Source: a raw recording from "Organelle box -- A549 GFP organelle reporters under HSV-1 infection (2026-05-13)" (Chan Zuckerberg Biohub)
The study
Live A549 human lung adenocarcinoma cells, each well carrying one GFP-tagged organelle marker out of eight, were left uninfected or infected with mCherry-tagged herpes simplex virus 1 (HSV-1) at MOI 3 and imaged on a spinning-disk confocal every 3 h. The collection allows organelles to be compared with and without infection.

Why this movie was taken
It is one of 9 uninfected control fields of the RAB11A marker (well D5); 16 infected fields come from well C5. Nobody chose it for what it shows. Four panels show one field. Top left: GFP-RAB11A, a marker for recycling endosomes, as a maximum projection that may not span the whole cell depth. Top right: label-free phase, one plane. Bottom left: the virus's mCherry channel, one plane; no virus was added to this well. Bottom right: Hoechst (DNA), one plane. There are 8 frames, at 0, 3, 6, 9, 12, 15, 18 and 21 h after virus was added to the infected wells; 0.352 µm per pixel. Cells can move, divide or detach unseen between frames. Fluorescence has fixed contrast and gamma 0.7, and the brightest parts can saturate. Bleaching, drift and focus are uncorrected. Fields of one well may overlap and are not independent replicates.

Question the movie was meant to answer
Without virus, do the RAB11A signal, the cells and their nuclei change over 21 h, and if so, how?

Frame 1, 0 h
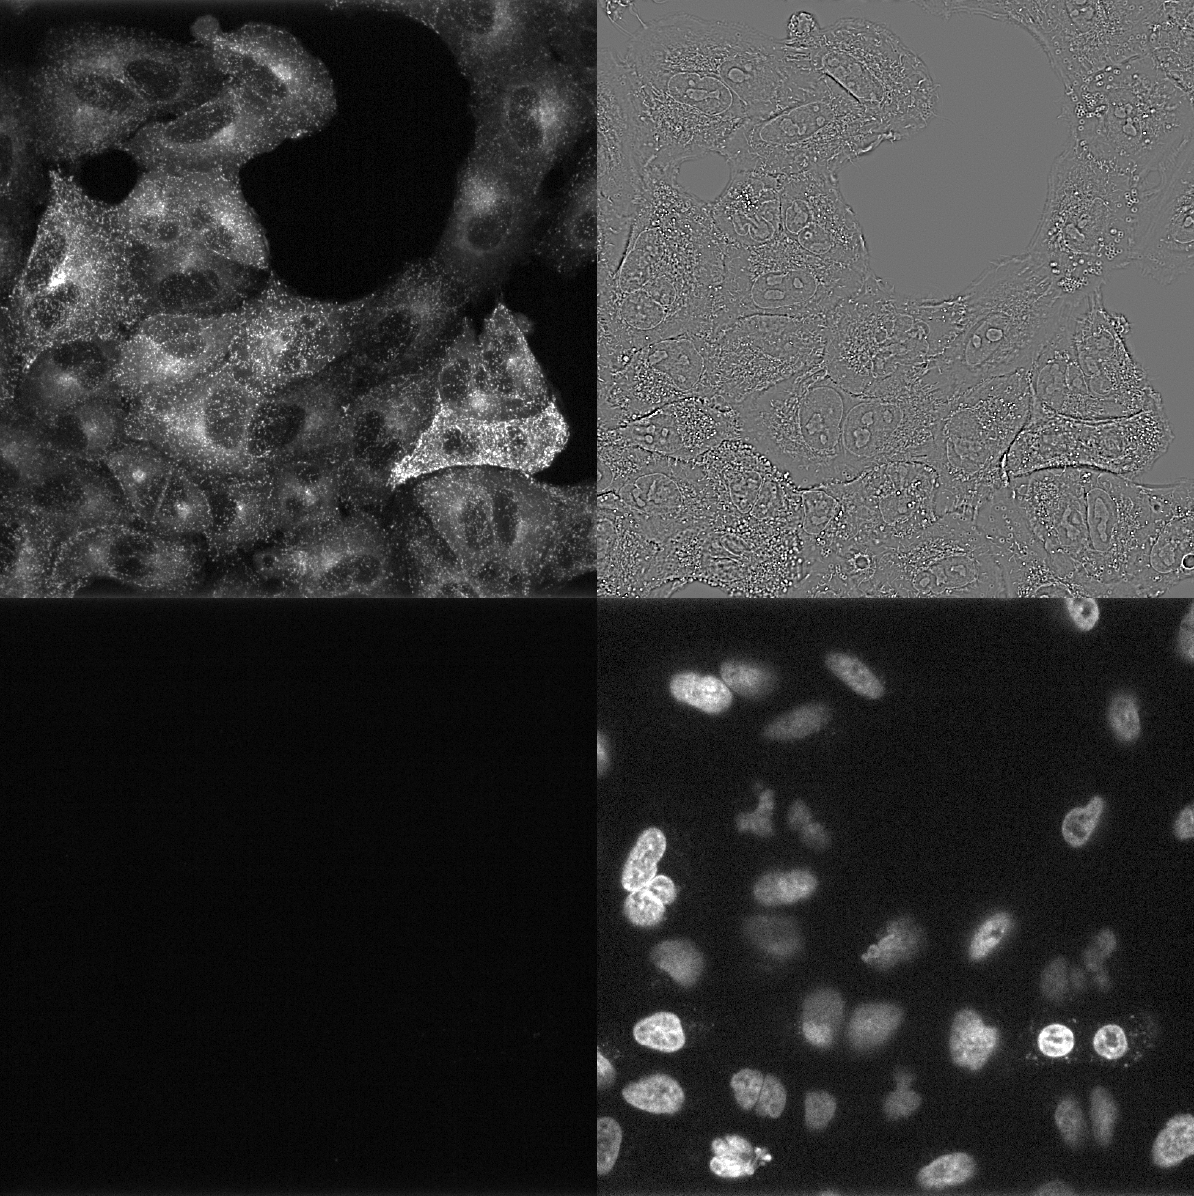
These A549 lung carcinoma cells run a membrane-recycling system. RAB11A, a small GTPase, sits in its GTP-bound form on recycling endosomes and recruits motor adaptors and tethers that return internalised receptors and adhesion proteins to the surface. In many cell types these endosomes gather near the centrosome and send carriers outward. Herpesviruses are thought to draw on such membranes for envelopment and exit, so this virus-free well shows how far the system drifts on its own.

At the start, many cells have that layout: a GFP-RAB11A concentration beside the nucleus, with fine puncta spread to the cell edges. Marker level varies widely between neighbours, probably from unequal expression, and the brightest cell may handle recycling abnormally because of excess RAB11A. The cells form a spread, flat sheet around open gaps, with nucleoli visible in phase, and the mCherry channel is dark, as expected without virus.

The nuclei are not uniformly normal. Several are lobed or fragmented, and the brightest GFP cell holds two compact, round nuclei with Hoechst-positive specks around them. Earlier failed divisions or chromosome mis-segregation probably explain many of these shapes, though Hoechst or handling stress could contribute. Infection cannot, so abnormal nuclei belong to the baseline.

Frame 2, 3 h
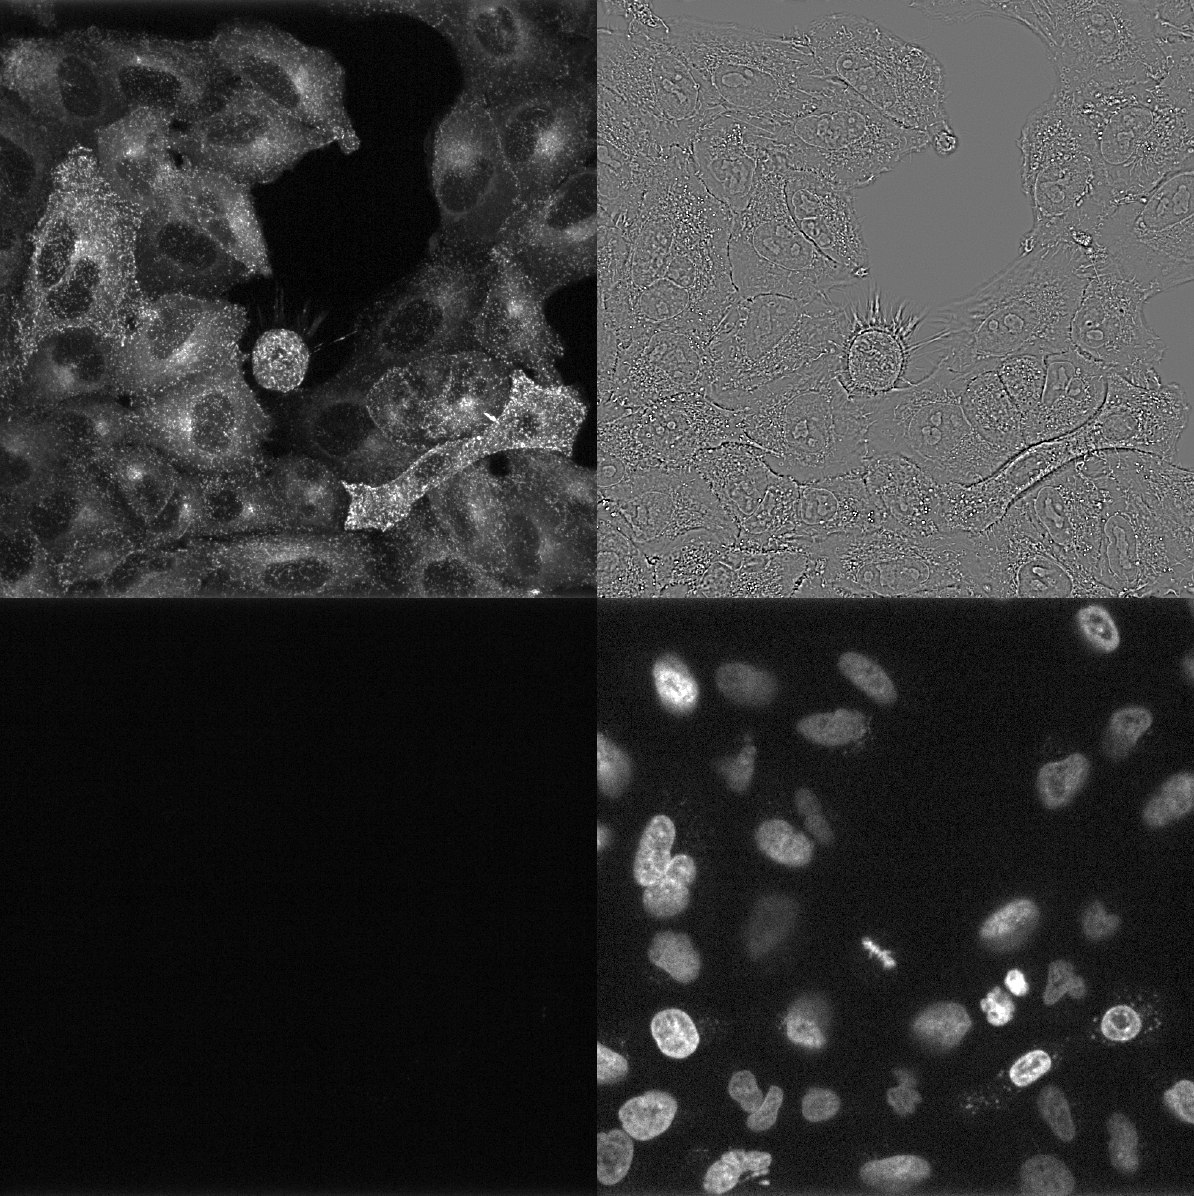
One cell at the edge of the large gap has entered mitosis: it has rounded up, and its Hoechst-stained chromosomes form a tight metaphase plate. It is probably the cell that had a nucleus with small bud-like bodies at this spot at 0 h. Retraction fibres, some carrying GFP-RAB11A, still anchor it and mark its former footprint. Its RAB11A fills the rounded body as puncta without the single juxtanuclear cluster typical of its neighbours. Rounding itself concentrates the signal, so its brightness need not mean more RAB11A.

The sheet is also motile. The small gap has closed and cells have advanced into the large one. The brightest cell has stretched into a dumbbell as its two nuclei moved apart, with Hoechst specks still around them, so it may be binucleate or two poorly resolved cells. Two compact, bright nuclear bodies nearby could be newly divided daughters or condensing, damaged chromatin. The other cells keep their clustered RAB11A, and the mCherry channel stays dark.

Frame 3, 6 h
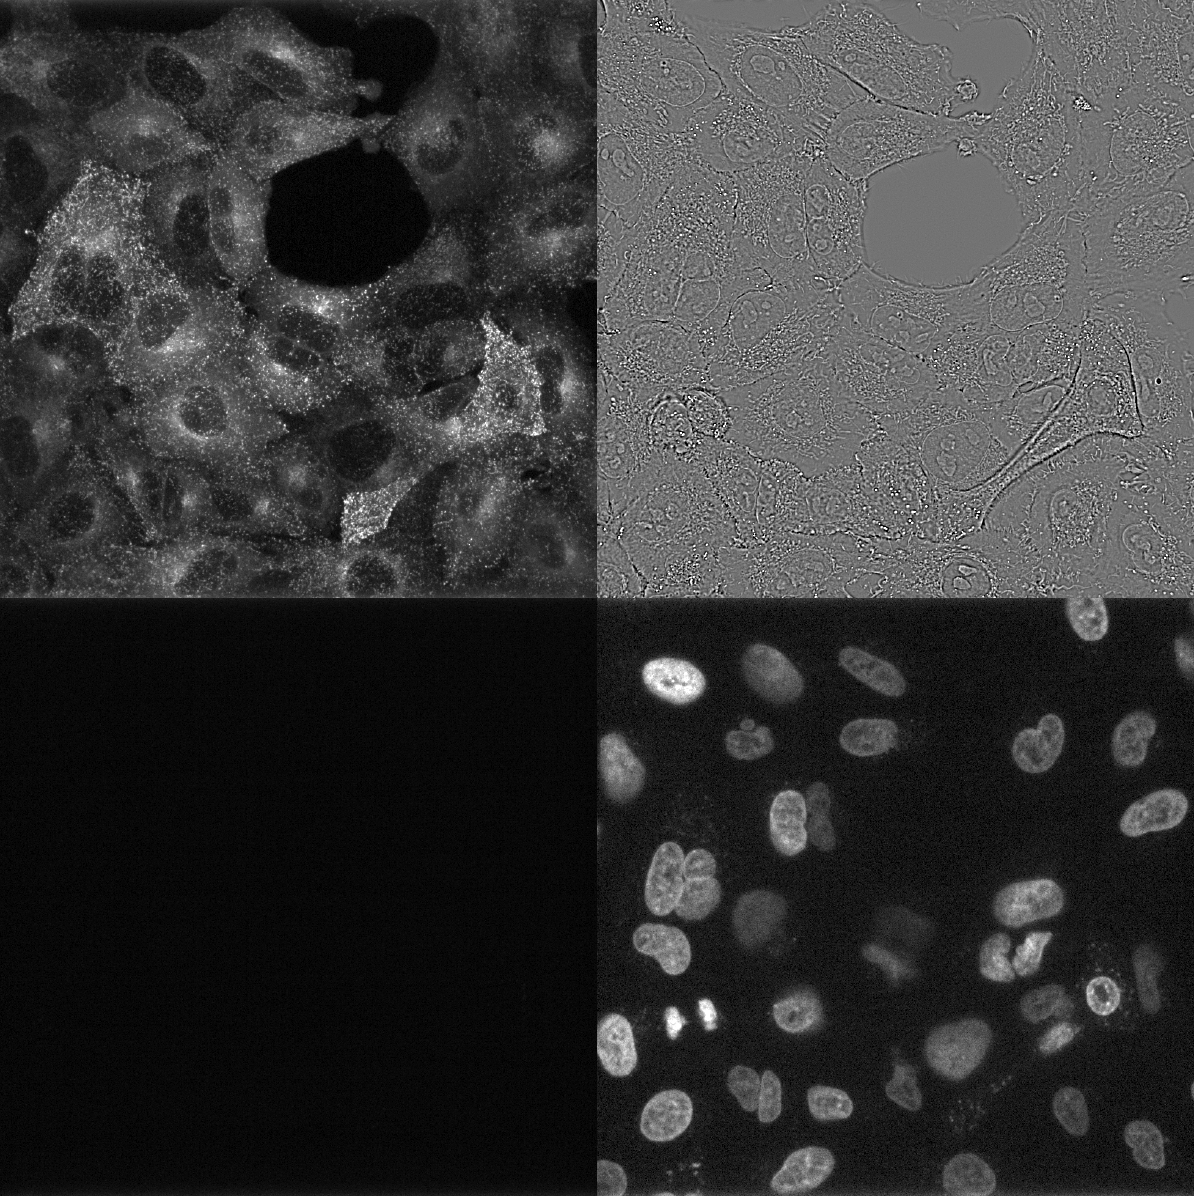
The cells keep dividing without virus. The metaphase cell has left mitosis: flat cells now occupy its place, with GFP-RAB11A gathered again beside a nucleus there. Its daughters are probably the two faint, poorly focused nuclei at this spot, although the division itself fell between frames. A second cell is now in late anaphase or telophase, with two compact chromatin masses inside a rounded pair in phase; its parent was probably the bright, round nucleus there at 3 h. The earlier pair of compact bodies has become two larger, dimmer nuclei, which favours newly divided daughters decondensing over dying chromatin.

Cells from opposite sides have met and split the large gap in two. The smooth, concave rim of the larger opening suggests edge tension, perhaps from actomyosin, alongside crawling. In the brightest cell, the GFP link between lobes has thinned. The lower lobe shows Hoechst specks but no nucleus in this plane; the second compact nucleus probably lies at the base of the link, about 21 µm from the first after 35 µm at 3 h, so the lobe is extending without it. Elsewhere, juxtanuclear RAB11A persists and mCherry stays dark.

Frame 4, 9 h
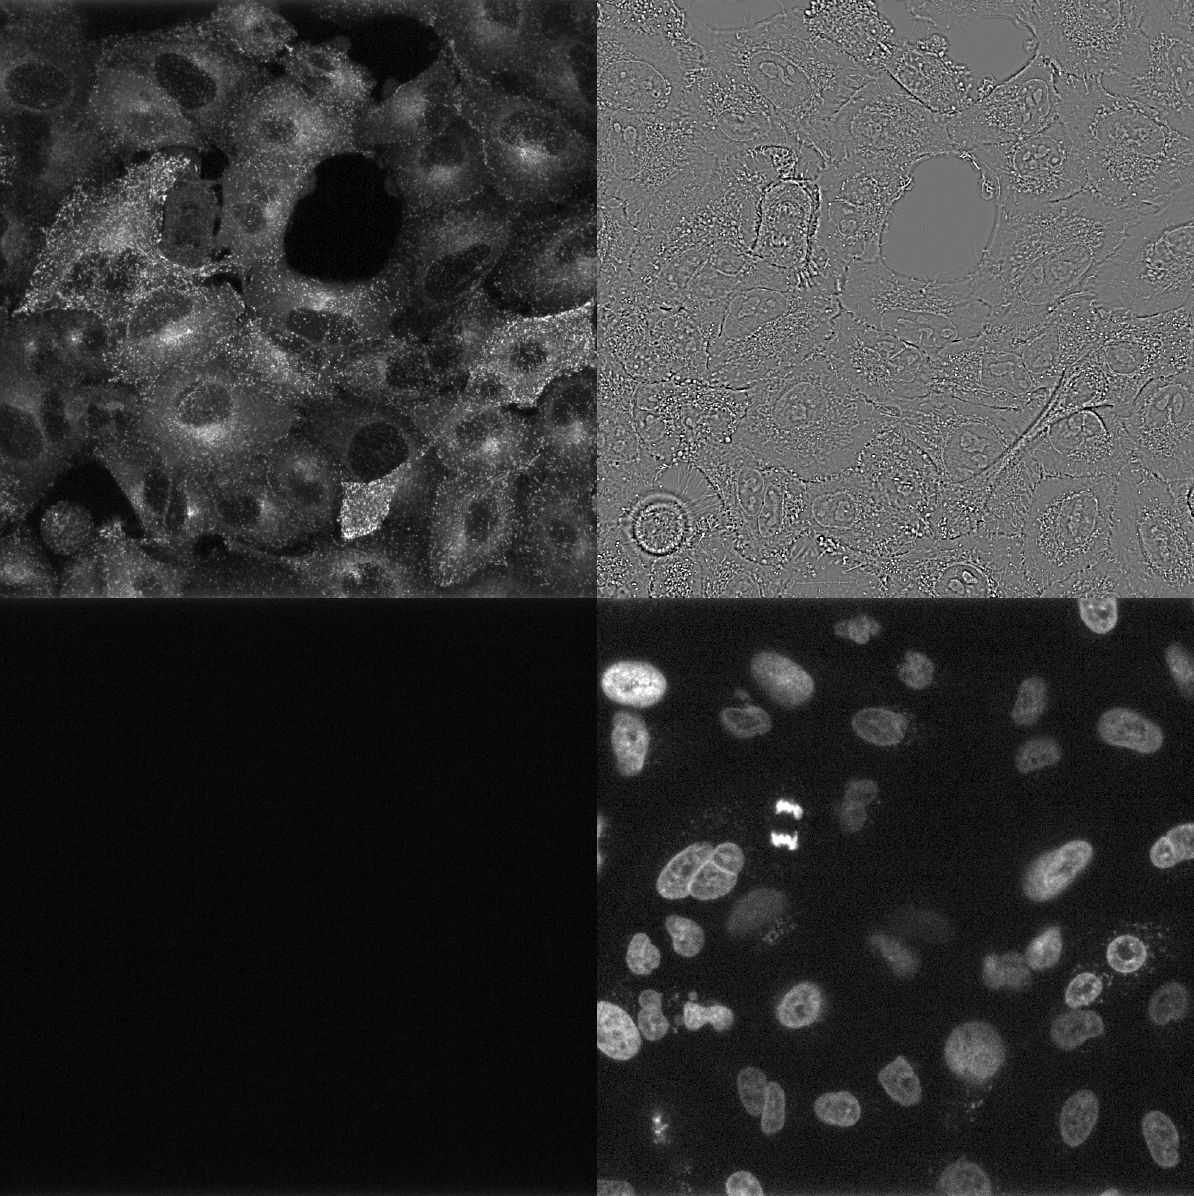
Division is now the main activity in this virus-free sheet. One cell is in anaphase: its sister chromatids have separated into two parallel, condensed plates. The cell has narrowed and pulled away from its neighbours, and its GFP-RAB11A is low and dispersed. Three single nuclei have each been replaced by a smaller pair, so those cells probably divided between frames. In one pair, RAB11A has already gathered into two compact clusters, consistent with recycling endosomes regrouping around each daughter's centrosome.

The telophase pair seen at 6 h has re-formed nuclei, but these are lobed with small bodies beside them, supporting chromosome mis-segregation as a source of the abnormal shapes.

Near the lower-left corner, a cell has rounded and opened a new gap. Its Hoechst signal is only small bright clumps, either mitotic chromosomes cut by this plane or a dying nucleus. The large opening keeps narrowing, and the brightest cell still trails a thin GFP link. mCherry remains dark.

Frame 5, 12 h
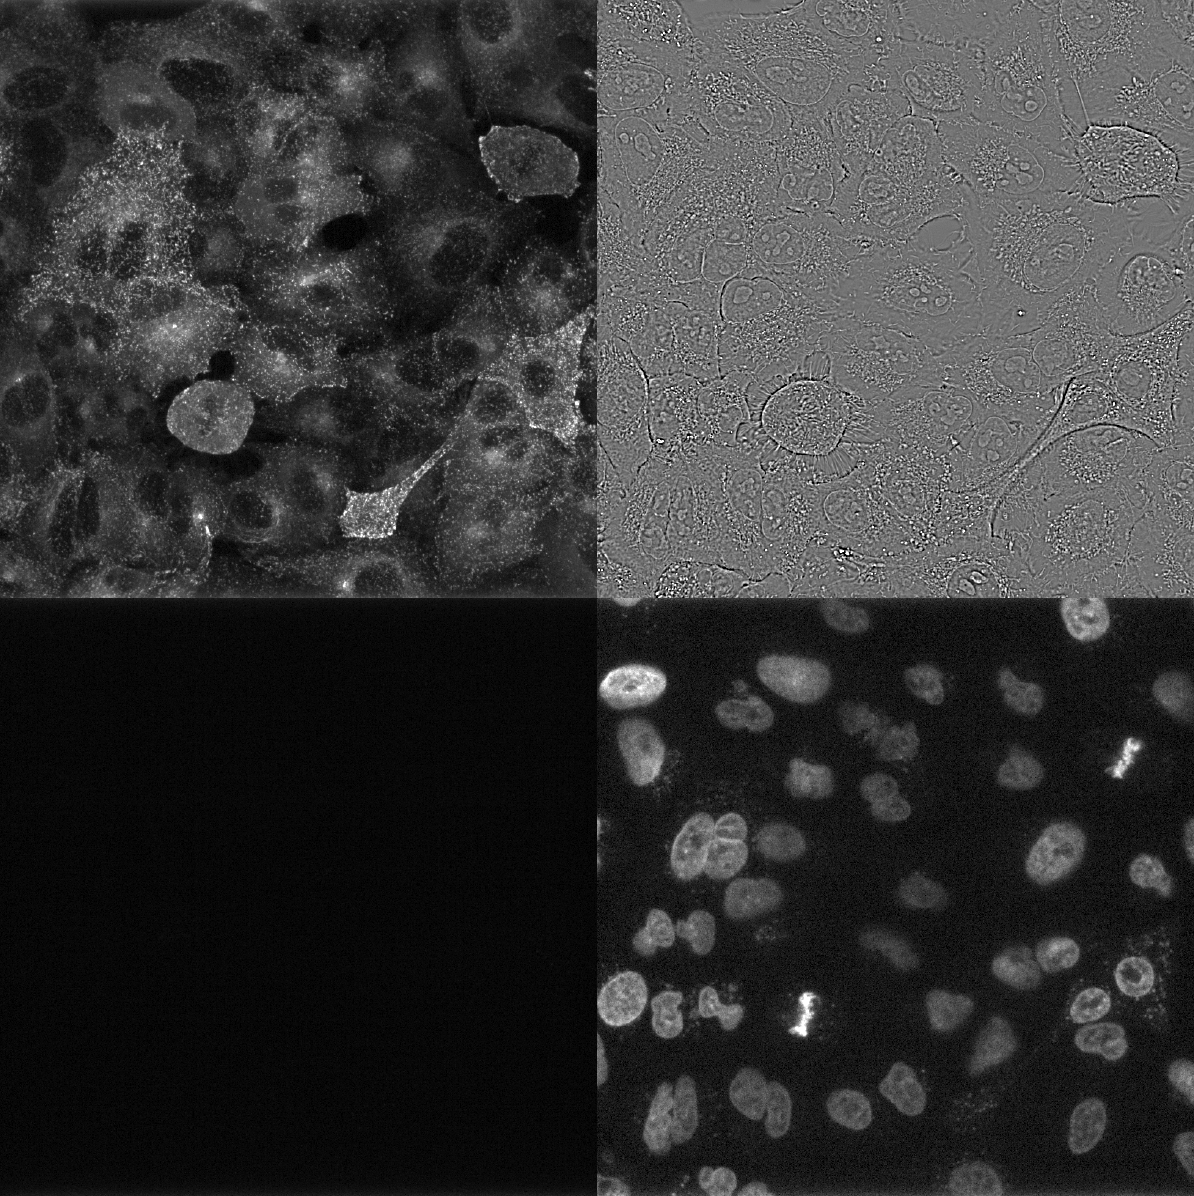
Two more cells have entered mitosis, and they show recycling endosomes reorganising. At 9 h each had a bright juxtanuclear GFP-RAB11A cluster. Now each has rounded onto retraction fibres, its chromosomes form a metaphase plate, and RAB11A fills the body without that cluster. Dispersal probably reflects mitotic changes in microtubules and motor recruitment; rounding can account for the brightness, so this need not mean more RAB11A.

Earlier divisions appear to have finished. Two interphase nuclei flank the former anaphase site, and the large round nucleus near the brightest cell's lower lobe has been replaced by a smaller pair, probably daughters. Two adjacent nuclei also occupy the place of the rounded lower-left cell, favouring mitosis over the dying nucleus considered earlier.

Respreading and crawling have closed the upper and lower-left gaps and shrunk the large opening to a small remnant. The brightest cell's link has thickened instead of breaking, so its lower lobe, still without a visible nucleus, may be a long process. The mCherry channel stays dark.

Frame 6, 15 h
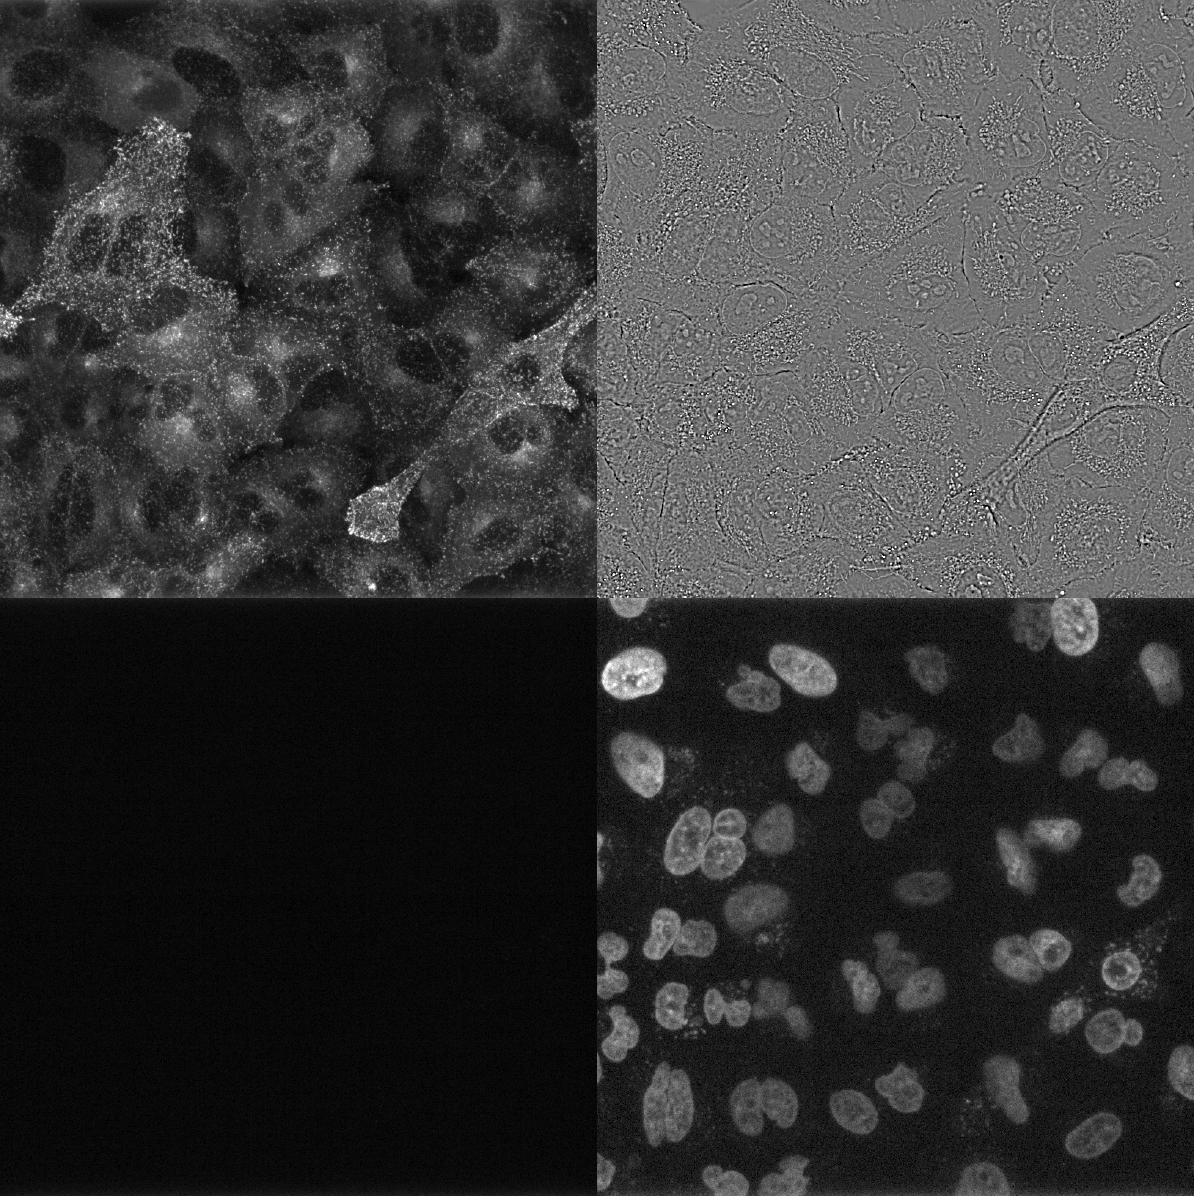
Both metaphase cells have completed division, and their recycling endosomes have regrouped. Paired nuclei flank each former plate, and the cells there have flattened. GFP-RAB11A again concentrates beside nuclei at these sites, about as strongly clustered as before metaphase at one and somewhat less at the other, consistent with mitotic dispersal being temporary. Some of these nuclei are already lobed or split, so unequal segregation or uneven nuclear reassembly probably keeps renewing the abnormal shapes without virus.

Other cells probably divided between frames: a large, smooth nucleus near the centre-right and a round one at the left edge have each been replaced by smaller bodies. No condensed plate or rounded cell is visible now, but with about four divisions completed since 12 h this is a chance of sampling rather than a pause in cycling.

Spreading and added cells have closed the last remnant of the large opening, leaving only a sliver of open surface at the top edge. The brightest cell's link has thickened further. Its second compact nucleus, with Hoechst specks, still lies along the base of that link, about 25 µm from the first, favouring one elongated, binucleate cell, though overlap with a neighbour is possible. mCherry stays dark.

